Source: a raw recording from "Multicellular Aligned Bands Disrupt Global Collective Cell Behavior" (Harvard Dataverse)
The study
The authors confine primary pig aortic valve interstitial cells to circular collagen islands, nominally 400 µm across, microcontact-printed on polyacrylamide gels of about 20 kPa, and study collective cell behaviour. Cell type is inferred from the paper, as the files are unlabelled.

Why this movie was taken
It is one of a collection of untreated islands in standard medium (DMEM, 10% FBS), imaged about daily to follow islands over the first days of culture. Separate experiments used time-lapse or calcium depletion. Grey is 10x phase contrast, with no fluorescent marker shown; about 1 µm per pixel (inferred). There are four frames, at 0, 27.5, 50.8 and 80.1 h (culture days 1 to 4); day 1 is about 24 h after seeding. Per the paper, medium was changed every 48 h and a caspase dye (not shown) was added before imaging. The island was relocated and cropped at each visit, so focus, optical contrast and position vary, and single cells cannot be followed between frames. Background was evened out and one fixed contrast applied.

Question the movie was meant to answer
How, if at all, do the arrangement and shape of cells across a confined island change over days in culture?

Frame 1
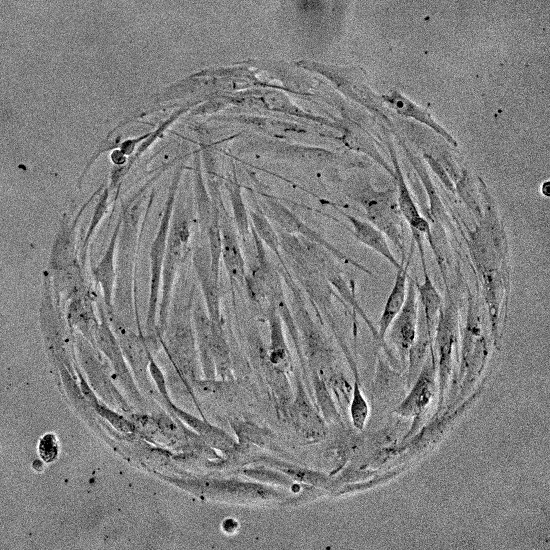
Valve interstitial cells are the fibroblast-like cells that maintain the collagen-rich matrix of the aortic valve leaflet. They grip collagen through integrins and pull on it with actomyosin, and in other work stiff substrates and serum push them toward a more contractile, myofibroblast-like state. Here the printed collagen gives them a circular adhesive area on a deformable gel, and the bare gel around it offers little to hold. The cells must therefore settle their orientation against the boundary and against one another, and the series asks whether that arrangement and their shapes change over days.

About a day after seeding, the cells have already spread into a nearly continuous island with a sharp circular border. Rim cells lie along the edge as a curved band, while most interior cells are long spindles running across the island in roughly parallel bundles that fan out from near one side of the rim. Edge guidance and neighbour-to-neighbour alignment probably produce these two orders, which must meet at an angle. Packing is still uneven: very flat or sparsely covered patches remain, and a teardrop-shaped cell with a long process stands thicker than its neighbours. The few rounded cells could be dividing, dying or loosely attached. Phase contrast does not report tension directly.

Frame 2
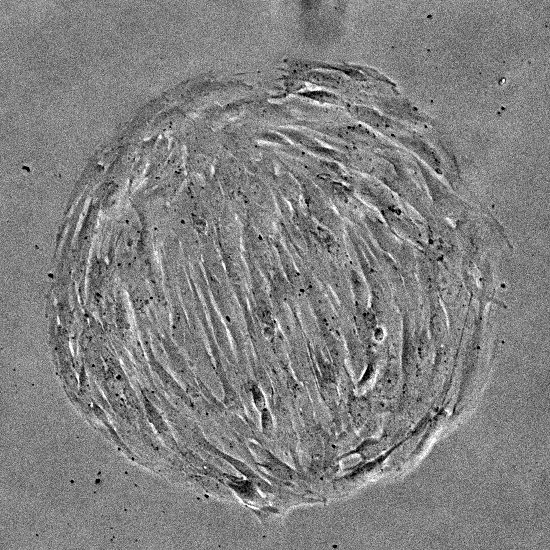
The interstitial cells have closed their gaps and become a continuous, more crowded sheet with stronger shared alignment. The bare-looking patches and the long processes that crossed the island a day ago are gone. Closely packed, slender cells now share one long axis across most of the interior, and the earlier fan is less evident. Proliferation in serum probably supplied much of the crowding, with further spreading contributing; two thick cells lying end to end could be recent daughters, but no division was captured. As spindles pack, sliding past misaligned neighbours becomes harder, so local contact guidance would spread a common orientation.

Rim cells still curve with the boundary. On one flank the direction turns gradually from rim to interior, while near the ends of the interior axis the two orders meet steeply. The border has become less regular, with small steps and a protruding tip, perhaps because edge cells pull inward or lose grip locally. Changed optics exaggerate cell edges, so thickness cannot be compared safely.

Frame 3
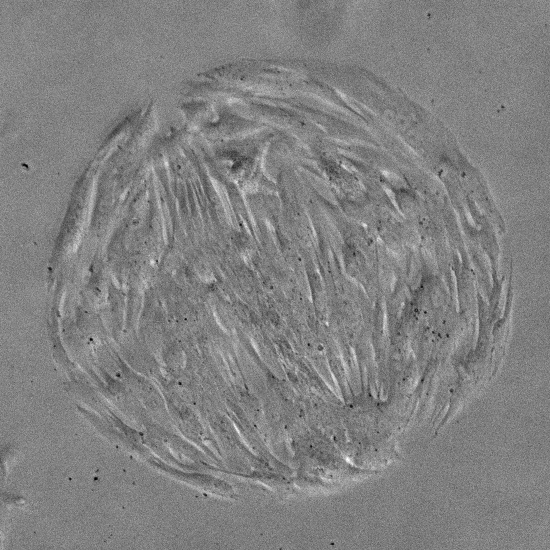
The confined sheet keeps its aligned interior, but the rim is giving way at both ends of the interior axis. Across the central region the cells still share the direction they had a day earlier, to within a few degrees, so the common orientation has held. The fanned bundles are local departures from it. At one end of the axis a notch some 40 µm deep interrupts the circumferential band, and spindles spread inward from it. At the opposite end the edge has also pulled in and the continuous rim band is missing: cells beside the gap point outward instead of following the boundary, and an inner group of spindles tapers and ends abruptly against a flatter-looking zone. Along both flanks, where rim and interior run nearly parallel, rim cells still follow the edge. The clearest loss of order inside is beside the notch, where cells meet at mixed angles.

The pattern fits a sheet pulling mainly along its long axis, because spindles that shorten would drag on the rim where they meet it end-on and would drag less on the flanks. Confined rat fibroblasts on soft supports pull in toward the pattern centre, and in those cells the related change in edge alignment needs contractility and cell-cell adhesion [PMC8478414]. Here tension is not reported, so local cell loss or weakened grip on the collagen could equally have opened the rim. The rounded and thick cells seen before are no longer evident; their fate was not captured.

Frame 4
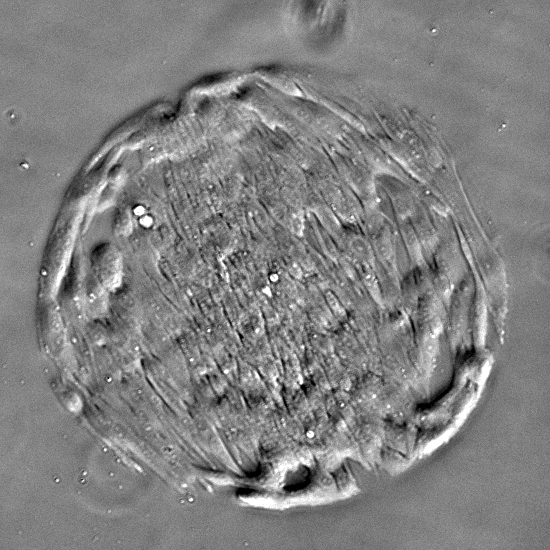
The interior stays committed to its axis while the rim at its two ends takes different courses. Short, tightly packed spindles run across most of the centre in the direction the sheet has kept throughout, which suggests that crowded neighbours now hold one another in place.

The old notch has shrunk to a shallow dent, with rim material now running nearly continuously past it. The opposite opening persists: it is now a narrow wedge between two heavy-looking rim segments, and the interior axis still meets the edge steeply there. Repair at one end and persistence at the other show that a rim gap is not bound to widen; migration, bridging or growth of neighbouring cells could each have narrowed the notch. Smooth, apparently cell-poor pockets lie just inside the rim, along one flank and near the remaining break. Rim cells have possibly bunched into contractile bands that pull away from their neighbours, although local cell loss could also leave such pockets. Relief-like contrast exaggerates thickness, but the wedge and the dent are changes in the outline of the sheet.

A few small, bright round cells, including a touching pair, could be dividing, dying or detaching.

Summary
Valve interstitial cells anchor to the printed collagen, pull on it with actomyosin and align with neighbours. The island edge probably guides rim cells around the circle, while contact between spindles favours a shared interior axis; these orders conflict where that axis meets the rim.

At 0 h (culture day 1) long spindles already fanned across a thin, unevenly covered island inside a curved rim band. By about 27 h cells had filled the gaps, probably through proliferation and spreading, and the interior was more uniformly aligned along the same axis. In the third frame (about 51 h by the camera timestamps, labelled 53 h) the interior kept that axis, but the rim had opened at both of its ends: a deep notch on one side and a pulled-in, interrupted edge opposite. By 80 h short, crowded spindles still followed the axis, the notch had become a dent, and the opposite opening persisted as a wedge between heavy-looking rim segments, with pockets inside the rim. Contraction and local cell loss could both contribute; neither was measured.

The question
The movie answers much of it for this island. The two-part arrangement, curved rim around an elongated interior, is present on day 1 and recognisable in all four frames, and the interior axis stays within roughly 10 degrees throughout. The interior's alignment tightens in the first day (order from about 0.8 to 0.9, where 1 is perfectly parallel) and is then largely maintained. What changes later is the rim: by about 51 h its cells stop following the boundary at the two axis ends, while the flanks stay circumferential. Cells go from long, separate spindles to slender, packed ones, appearing shortest at 80 h; that shape trend is less certain because cell borders are hard to trace and optics differ between visits. Three other untreated islands of the archive also gain interior order, keep their own axis and develop rim gaps at one or both ends of it by day 3 or 4. The pattern is therefore not peculiar to this island, but daily snapshots cannot establish its cause.

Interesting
1. The rim fails at the ends of the interior axis: both ends are open by about 51 h, one of them near where the 0 h fan converged. End-on pulling by aligned spindles may concentrate stress there. Good confidence in the location, since other islands share it; low in the mechanism. Test by mapping orientation and traction in time-lapse across many islands, then inhibiting myosin.

2. The notch was largely closed by 80 h while the opposite opening persisted, and in another untreated island a gap grew deep over the same interval. The rim may repair some breaks by cell migration, bridging or local growth, and fail at others. Fairly confident the notch narrowed; unsure how. Test with frequent imaging of nuclear and actin reporters, with and without blocking proliferation.

3. Heavy rim segments border smooth pockets at 80 h, suggesting that rim cells bunch into multilayered cables and pull away from the sheet. Low to moderate confidence, since relief contrast mimics thickness and cell loss could leave pockets. Test with confocal sections for nuclei, actin, smooth-muscle actin and collagen, plus a death marker.

